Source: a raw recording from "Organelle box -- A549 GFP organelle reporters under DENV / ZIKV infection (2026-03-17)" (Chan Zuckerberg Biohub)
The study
Live A549 human lung adenocarcinoma cells, each well carrying one GFP-tagged organelle marker, were imaged in 3D on a spinning-disk confocal every 6 h under Dengue infection, Zika infection or no infection (two control wells). The collection allows organelle markers and cell appearance to be compared across these conditions.

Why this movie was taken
It is one uninfected control field, well A3, one of 18 control fields with this marker; it was not selected for any event. Left panel: GFP-tagged ACTB, marking the actin cytoskeleton, as a maximum projection that may not span the whole cell depth. Right panel: label-free phase of the same field, one plane, reconstructed from brightfield. No virus was added to this well, and no channel reports infection. There are 5 frames, at 0, 6, 12, 18 and 24 h after the first frame; scale 0.353 µm per pixel. GFP is reduced in size and shown with fixed contrast and gamma 0.7, so the brightest parts can saturate. Bleaching, drift and focus are not corrected. Cells can move, divide or detach unseen between frames, so following individual cells is uncertain. Fields of one well may overlap and are not independent replicates.

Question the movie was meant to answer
Without virus, what do the number, shape and arrangement of the cells and their GFP-ACTB signal do over 24 h, as a baseline for the infected wells?

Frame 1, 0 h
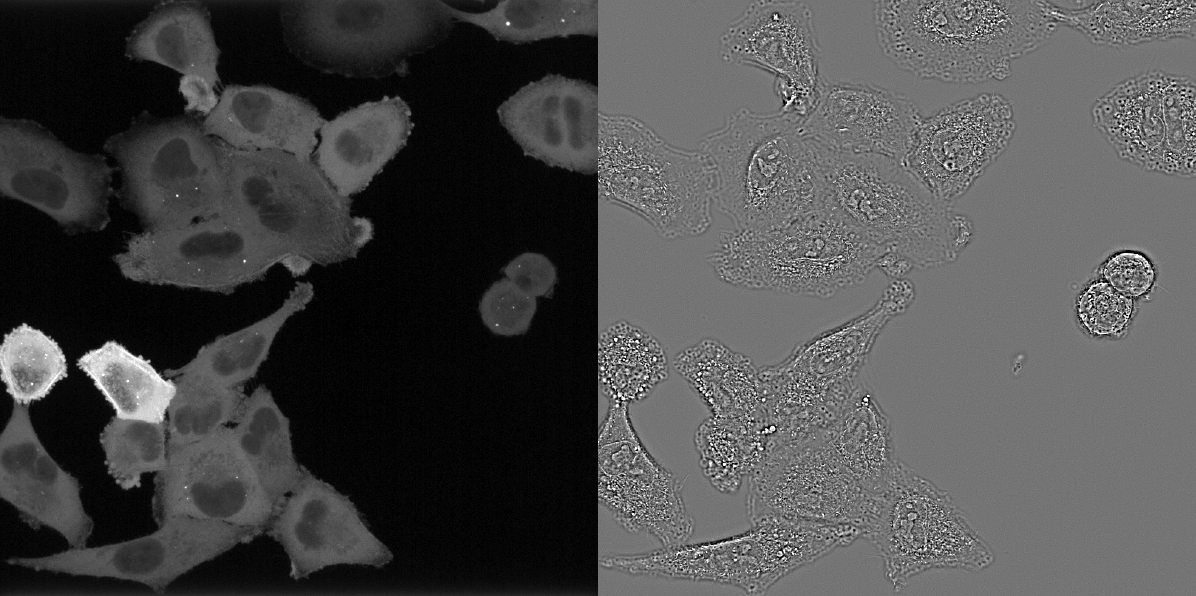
These A549 cells are lung carcinoma epithelial cells that crawl, adhere to neighbours and divide by remodelling actin. Monomers polymerise at the cell margin to push out protrusions, while myosin pulls on cortical filaments to set tension and, in division, to round and cleave the cell. GFP-ACTB reports both monomers and filaments, so it reads out actin level and distribution together. With no virus added, this field asks how much cell number, shape and actin change on their own over a day.

At the start, about twenty cells form two loose islands plus scattered individuals, with ample bare substrate to spread into. Most are flat and well attached, with a diffuse cytoplasmic haze, probably largely unpolymerised actin, around darker nuclei. Filaments stand out mainly as thin cortical lines, with spiky or ruffled free edges and few obvious stress fibres. One cell extends a long process toward the upper island. Two neighbouring cells carry far more signal, probably from higher tagged-actin expression, although their compact, thicker shape may add to it. Several cells have lobed or paired nuclei, suggesting some are binucleate. The two rounded, touching cells away from the islands could be daughters just after division, but poorly attached cells would look similar.

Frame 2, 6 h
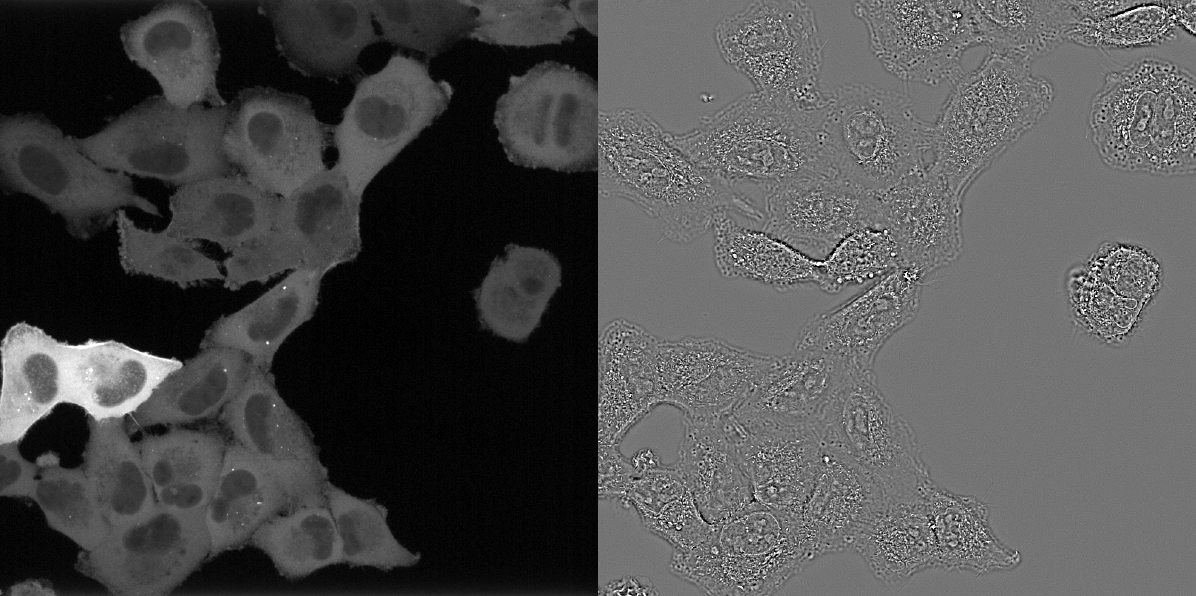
The cells have been spreading and making contacts, closing the gap between the two islands. The cell that reached upward at 0 h now appears to bridge them, and at the top another stretched cell links the upper island to its neighbours. The two high-actin cells have flattened and met. Their knobby margins are now smoother, with cortical actin lines along free edges, and the edge beside the gap curves inward, as expected if actomyosin tension pulls between adhesions. They remain about four times brighter than other cells after spreading, so higher tagged-actin expression now explains their signal better than thickness.

About 30 cells are visible, up from about 22, with several near the frame edge. In the upper island two small, thick-edged cells lie side by side where one flat cell lay, and in the lower island two cells meet along a straight border where one lobed-nucleus cell sat. Both pairs are probably daughters of unseen divisions, though migration could also explain them. The cell with paired nuclei still has both inside one outline, supporting binucleation. The rounded pair has flattened only partly and now shares a compact outline; its origin remains unclear.

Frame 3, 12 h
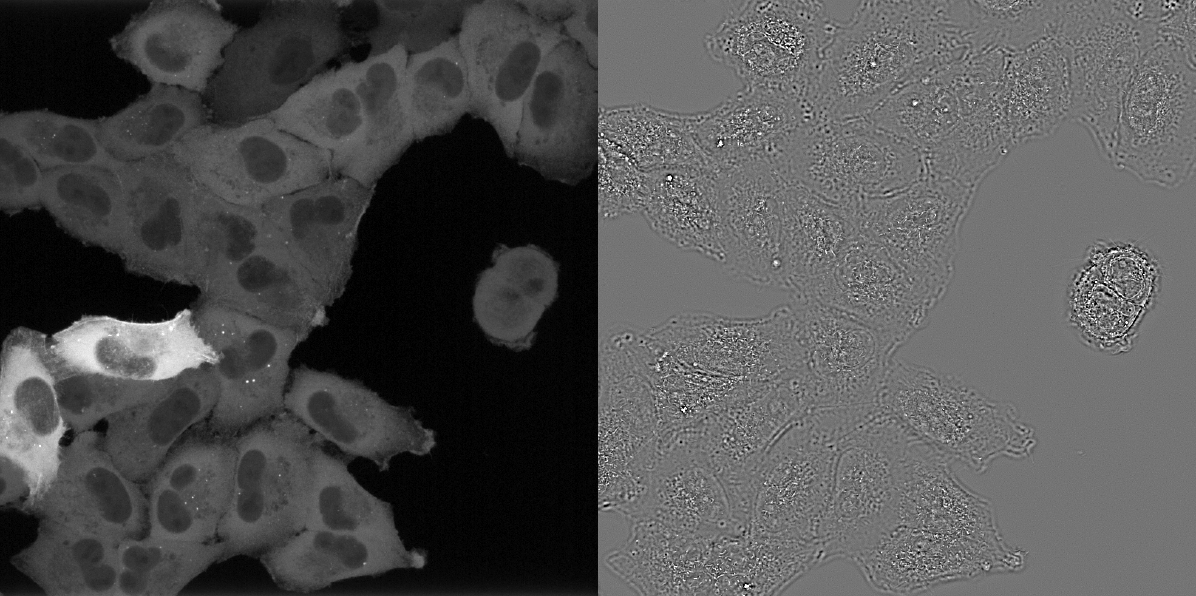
The two islands have joined into one broad sheet through continued spreading and cell-cell contact, and cells now cover about 63% of the field, against 49% at 6 h. The bridge has widened from about 20 to 50 µm, roughly two cells across, and the small openings between cells along the upper island's lower edge have closed, although a bare inlet remains beside the bridge. About 35 cells are visible, up from roughly 30. Unseen divisions could explain this, but so could migration into the field, and no cell is caught dividing.

The bodies of the two high-actin cells have moved apart and elongated in different directions, with a dimmer neighbour between them. A thin lamella, about twice as bright as that neighbour, still joins them near the free edge. Their broad contact has therefore narrowed, as in motile carcinoma cells that remodel junctions, but it has not clearly been lost. One keeps a strong actin line along an inward-curved free edge, supporting cortical tension there, and bears spiky actin processes at its ends, which could be protrusive or retracting. Both still far outshine their neighbours, consistent with stable expression differences.

The isolated pair still forms two compact bodies with a border between them, but it has spread slowly, its footprint growing from about 540 to 850 µm² in 12 h. It is therefore attached, though it spreads much less than the sheet cells; strong mutual adhesion or weak substrate adhesion could explain this.

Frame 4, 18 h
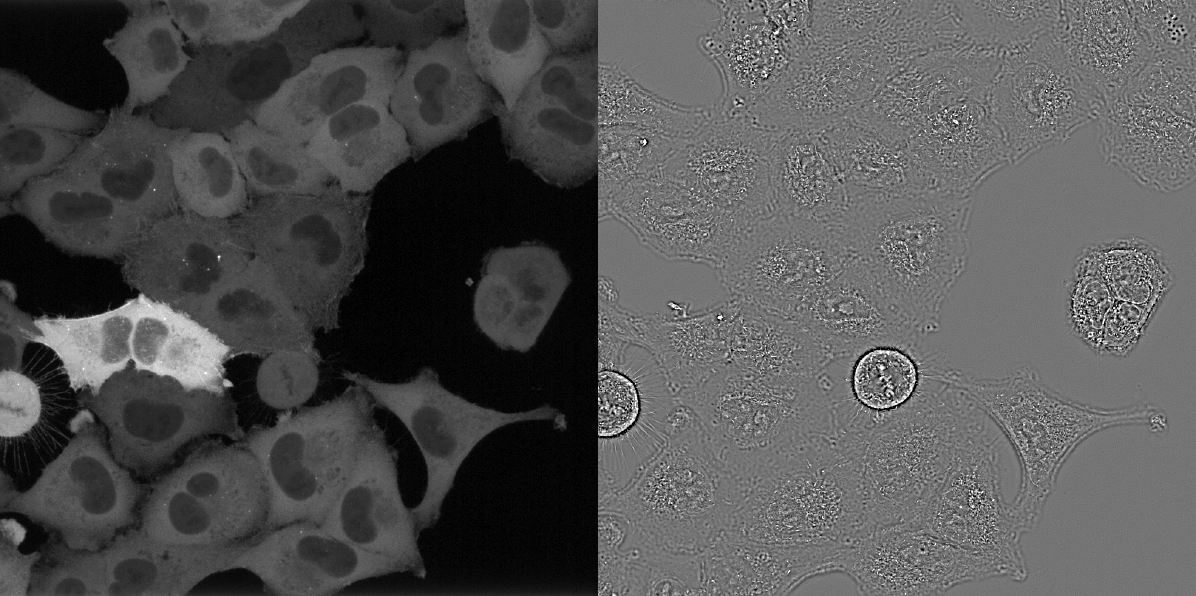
Two cells are caught in mitosis, the first direct evidence that this control population is proliferating. Each has rounded into a sphere, as expected when cortical actomyosin stiffens and adhesions are remodelled. GFP-ACTB now fills each cell except a narrow central bar, most likely aligned chromosomes excluding actin after nuclear envelope breakdown, so both look near metaphase. Fine actin-containing retraction fibres radiate from both, more strongly from the brighter one, probably the left high-actin cell, and mark where each had been spread; in other cells such fibres help guide the spindle and respreading (PMC7614879). Rounding has opened gaps around both cells.

The other high-actin cell now shows two closely apposed nuclei where a lobed nucleus lay. Nuclear reshaping or an unseen division, with or without completed cytokinesis, could explain this. The cell at the lower sheet's free edge has stretched and partly separated, extending a long process.

The isolated pair has become three compartments separated by borders, each apparently with its own nucleus, and its footprint has reached about 980 µm². One of its two cells has therefore probably divided since 12 h, so this is more likely a small, tightly adherent, growing colony than one multinucleate cell.

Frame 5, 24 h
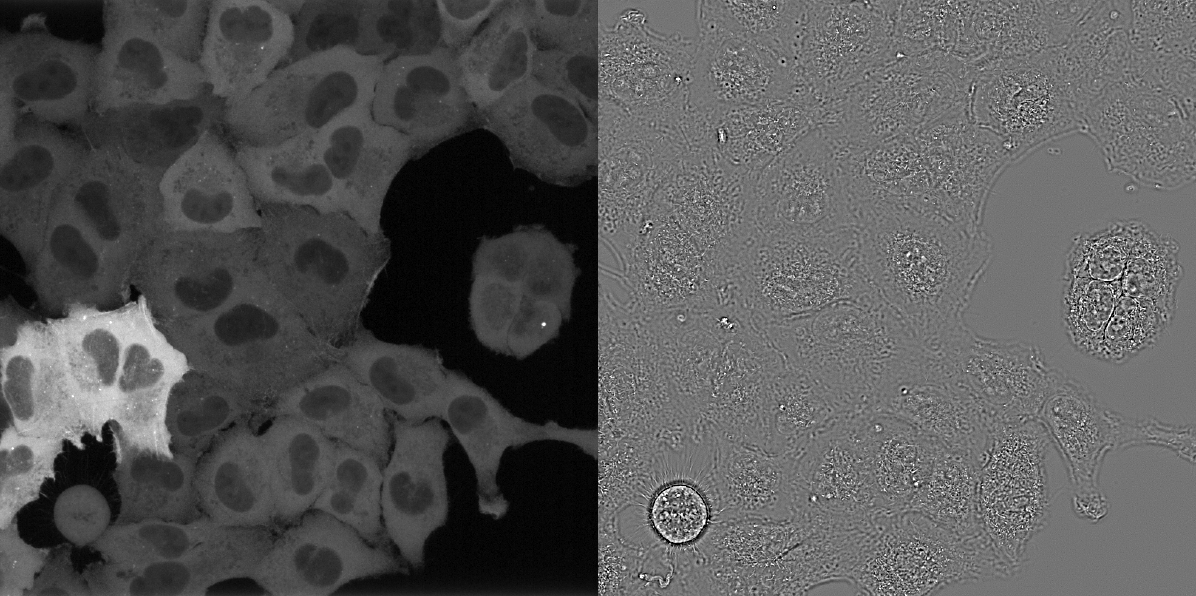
The control cells are still proliferating and filling in the substrate. The two cells in mitosis at 18 h are no longer round. Where the high-actin one sat, two similarly bright cells now lie flattened, probably its daughters, which would place division and respreading within 6 h. The dimmer one's daughters may be among the flat cells near its old site, but cannot be identified.

Another cell has rounded, probably the one previously spread at the lower left. Actin-containing retraction fibres span the gap around it, and GFP-ACTB is excluded from a faint central bar, suggesting near-metaphase chromosomes. The other high-actin cell's two nuclei still share one apparent outline, favouring binucleation.

About 45 cells now cover about 80% of the field in a nearly continuous sheet, roughly double the starting number, through division and possibly immigration. Untreated A549 cells in another study doubled in about 24 h (PMC7781920), so division alone could account for this. The isolated cluster now has four compartments with borders between them and covers about 1,400 µm², so it has probably gained a fourth cell while staying compact. Across 24 h, uninfected cells therefore changed shape, actin arrangement and number substantially, while the marked differences in GFP-ACTB brightness between cells persisted, the high-actin cells remaining about four times brighter.

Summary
A549 cells spread by polymerising actin at their margins, while myosin tenses the cortex and rounds cells for mitosis. At 0 h, about 22 cells formed two loose islands. By 6 h they were bridging the gap, and by 12 h one sheet had formed, as cells spread and made contacts. Contacts stayed changeable: the two high-actin cells met broadly by 6 h, and by 12 h their bodies had moved apart but a thin lamella still joined them.

At 18 h, two cells were spherical with a bar excluding GFP-ACTB, so probably near metaphase, and radiating fibres around both marked where they had been spread. By 24 h neither was still round, two flat, bright cells near the high-actin one's site were probably its daughters, and another cell had rounded. About 45 cells now formed a nearly continuous sheet over about 80% of the field, up from 41% at the start. GFP-ACTB stayed mostly diffuse with thin cortical lines, few obvious stress fibres and lasting brightness differences between cells.

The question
The movie answers this partly. Without virus, cell number roughly doubled (0 and 24 h), scattered islands became a sheet (6 and 12 h), and cells alternated between flat, elongated and mitotically round shapes (18 and 24 h). Two other control fields, one in the second well, also filled in, from 41 to 85% and from 55 to 92% cover. Infected wells should therefore not be scored on rounding, gaps or retraction fibres alone, since healthy division produces all three.

Division clearly contributes, and the rise fits a doubling time near 24 h reported for untreated A549 cells (PMC7781920), but immigration cannot be separated from it at 6 h intervals, and edge cells make counts approximate. Actin arrangement is readable and so are brightness ratios between cells, since very few pixels saturate. Absolute actin level is not, because bleaching is uncorrected and the projection mixes level with thickness. Three fields cannot give the variation between wells.

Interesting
1. The isolated pair never scattered. It held two bodies from 0 to 12 h, three bordered compartments at 18 h and four at 24 h, while its footprint grew from about 540 to 1,400 µm². This is probably a small clone dividing with strong mutual adhesion and weak spreading; A549 clones differ in thickness and clustering (PMC4488158). Confidence is moderate to high for compact growth and low for the cause. Membrane and nuclear labels, E-cadherin and paxillin staining and faster imaging would test it.

2. Several cells have paired or lobed nuclei. One pair shares an outline at 0 and 6 h, a lower-island cell at 12 and 18 h holds two unequal nuclei, and a high-actin cell holds two nuclei at 18 and 24 h. Failed cytokinesis is possible, but so are fusion, nuclear reshaping or closely packed daughters. Confidence in binucleation is moderate. A histone reporter with a membrane marker, imaged every few minutes, would show the origin.

3. High GFP-ACTB appears to persist through division: the high-actin cells stay about four times brighter than the rest at every time point, and the probable daughters remain bright. This suggests inherited expression differences, and that high tagged actin does not prevent mitosis. Confidence is moderate because lineage is inferred. Sorting bright and dim cells, then following clones and measuring tagged and total actin, would test it.

